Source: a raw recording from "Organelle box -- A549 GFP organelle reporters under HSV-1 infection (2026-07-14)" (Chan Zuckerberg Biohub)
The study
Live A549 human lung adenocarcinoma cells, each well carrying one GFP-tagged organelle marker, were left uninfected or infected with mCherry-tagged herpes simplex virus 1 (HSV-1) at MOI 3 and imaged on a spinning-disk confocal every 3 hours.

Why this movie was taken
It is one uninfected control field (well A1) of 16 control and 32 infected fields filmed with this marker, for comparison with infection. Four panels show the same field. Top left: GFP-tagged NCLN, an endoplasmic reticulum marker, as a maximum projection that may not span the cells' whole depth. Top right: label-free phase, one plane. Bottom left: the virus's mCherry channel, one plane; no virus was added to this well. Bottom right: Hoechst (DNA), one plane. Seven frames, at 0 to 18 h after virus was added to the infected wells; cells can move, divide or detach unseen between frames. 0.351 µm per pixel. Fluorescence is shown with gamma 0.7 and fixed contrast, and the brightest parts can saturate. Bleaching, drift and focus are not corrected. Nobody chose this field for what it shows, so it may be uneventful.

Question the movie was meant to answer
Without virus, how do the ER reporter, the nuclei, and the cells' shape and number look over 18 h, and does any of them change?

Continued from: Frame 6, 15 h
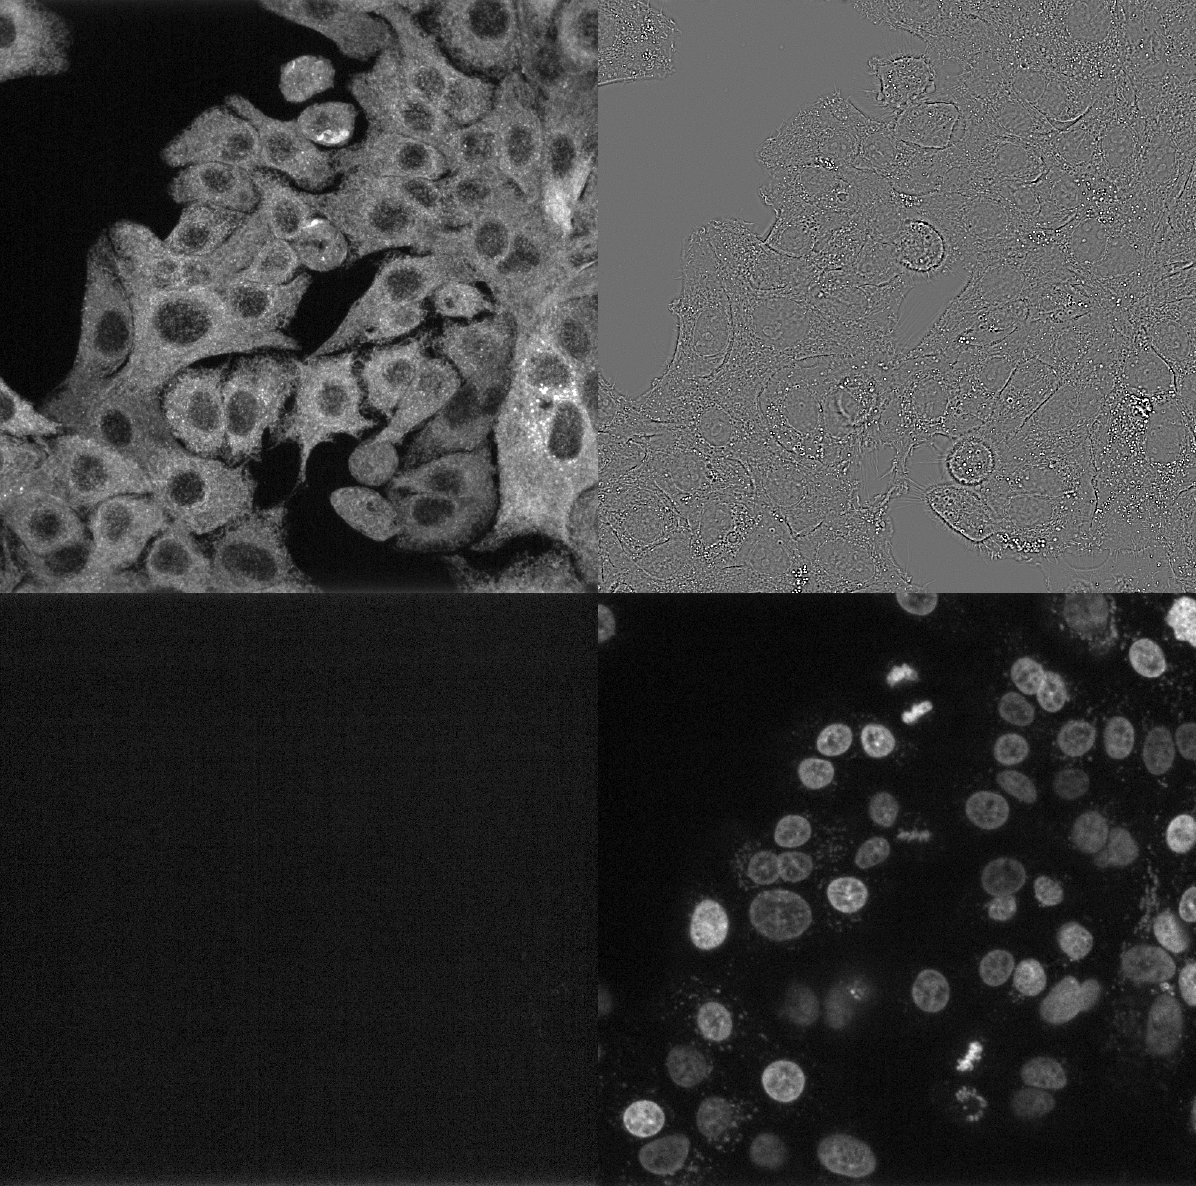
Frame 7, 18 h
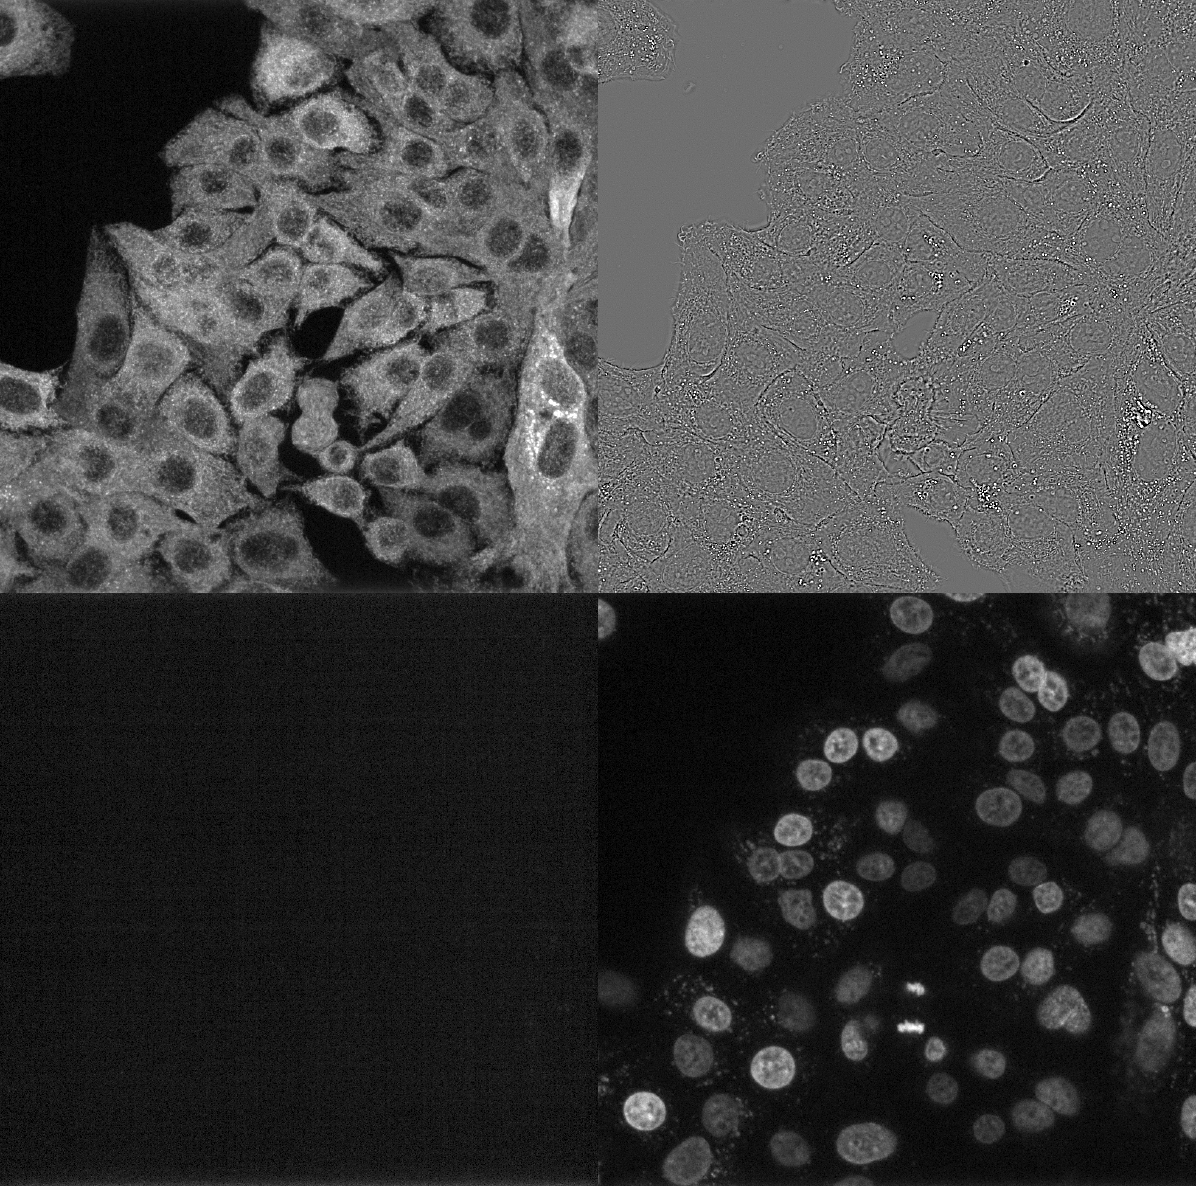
The cells that were in mitosis have now left it, while another is being cut in two. A dumbbell-shaped cell in the mid-island has two compact chromatin bars about 14 µm apart and a furrow between them, so cytokinesis is under way. NCLN fills both halves without nuclear exclusion, as expected before nuclei expand.

The upper pair and the metaphase cell's daughters have respread with oval nuclei, and their dense NCLN patches are gone, supporting transient mitotic ER gathering. Below the island, the two mitotic cells have given way to four small cells with separate nuclei, so the cell with the lobed nucleus probably completed division. The very large nucleus on the left has probably also yielded two, and so has a large nucleus in the right-centre. Respreading daughters have narrowed the wide gap by about half, to roughly 290 µm².

Over 18 h, nuclei have risen from about 46 to about 69. Divisions seen or inferred account for about 16 of the extra 23; cells entering from the edges probably supply most of the rest. Interphase NCLN remains cytoplasmic, with puncta persisting in the large NCLN-rich cell, and mCherry stays at background.

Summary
These uninfected A549 cells live as an adherent, cohesive sheet that keeps dividing and spreading. The metaphase cell at 0 h has become two flattened cells by 3 h. The island's margins advance by 6 h, and an NCLN-rich cell, apparently binucleate, sends a broad protrusive front across the bay by 9 h, its body following by 12 h. A pair of cells is leaving mitosis at 12 h, at least four cells or fresh daughter pairs are at mitotic stages at 15 h, and one cell is in cytokinesis at 18 h.

Division and migration are coupled. Rounding probably withdraws a cell's spread body and opens gaps: the slit beside the metaphase cell widens to about 540 µm² at 15 h, and respreading has closed about half of it by 18 h. The ER follows the cell cycle: NCLN is cytoplasmic and largely excluded from interphase nuclei, enters the former nuclear space in mitosis, and is excluded again as daughter nuclei expand. No cell visibly dies, though loss between frames cannot be ruled out and one rounded body at 15 h is unidentified.

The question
The movie answers this clearly for appearance and partly for amounts. All frames show a cytoplasmic interphase ER reporter varying between neighbours, with no lasting rearrangement. Most nuclei stay smooth ovals of similar size (median about 125 µm²); the exceptions are mitoses and a few lobed nuclei. Cells round transiently to divide, then respread, and the sheet grows from about 55% to 80% of the field. Nuclei rise from about 46 at 0 h to 69 at 18 h, equivalent to doubling in about 31 h if none immigrated, or about 40 h counting only the roughly 16 divisions seen or inferred. mCherry stays at background.

Cytoplasmic NCLN brightness drifts down by about 18% and nuclear Hoechst by about half. Two other control fields lose about 17% and 8% of NCLN while also spreading, so a modest decline belongs to the control condition, but bleaching, thinner cells, focus and lower expression cannot be separated, and three fields do not establish the full control range. Mitotic rounding should not be mistaken for infection-induced rounding: here it is reversed within 3 h, whereas in one infected field cell coverage falls from about 61% to 37%.

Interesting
1. A cell with a lobed nucleus (0–12 h) apparently enters mitosis at 15 h, and small daughters occupy its place at 18 h. An abnormal nucleus may not block cycling, although the cell with a two-lobed nucleus at the island's right margin did not divide in 18 h. I am moderately confident, given the 3 h gaps. Filming labelled histone every few minutes, then counting chromosomes, would test it.

2. Dense NCLN patches appear in the metaphase cell and one upper daughter at 15 h and are gone by 18 h, but the 0 h metaphase cell and the 18 h dividing cell lack obvious ones. They could be gathered ER that only some mitotic cells form, or thickness in the projection. Confidence is low to moderate. Full-depth stacks with a second ER marker and untagged cells would separate these.

3. Hoechst-positive specks surround some nuclei throughout, and also appear in another control field and, at 0 h, in an infected one. They could be dye in lysosomes, mitochondrial DNA or mycoplasma. I am confident they are there but not of their identity. Lysosomal and mitochondrial co-staining, plus mycoplasma PCR, would distinguish them.

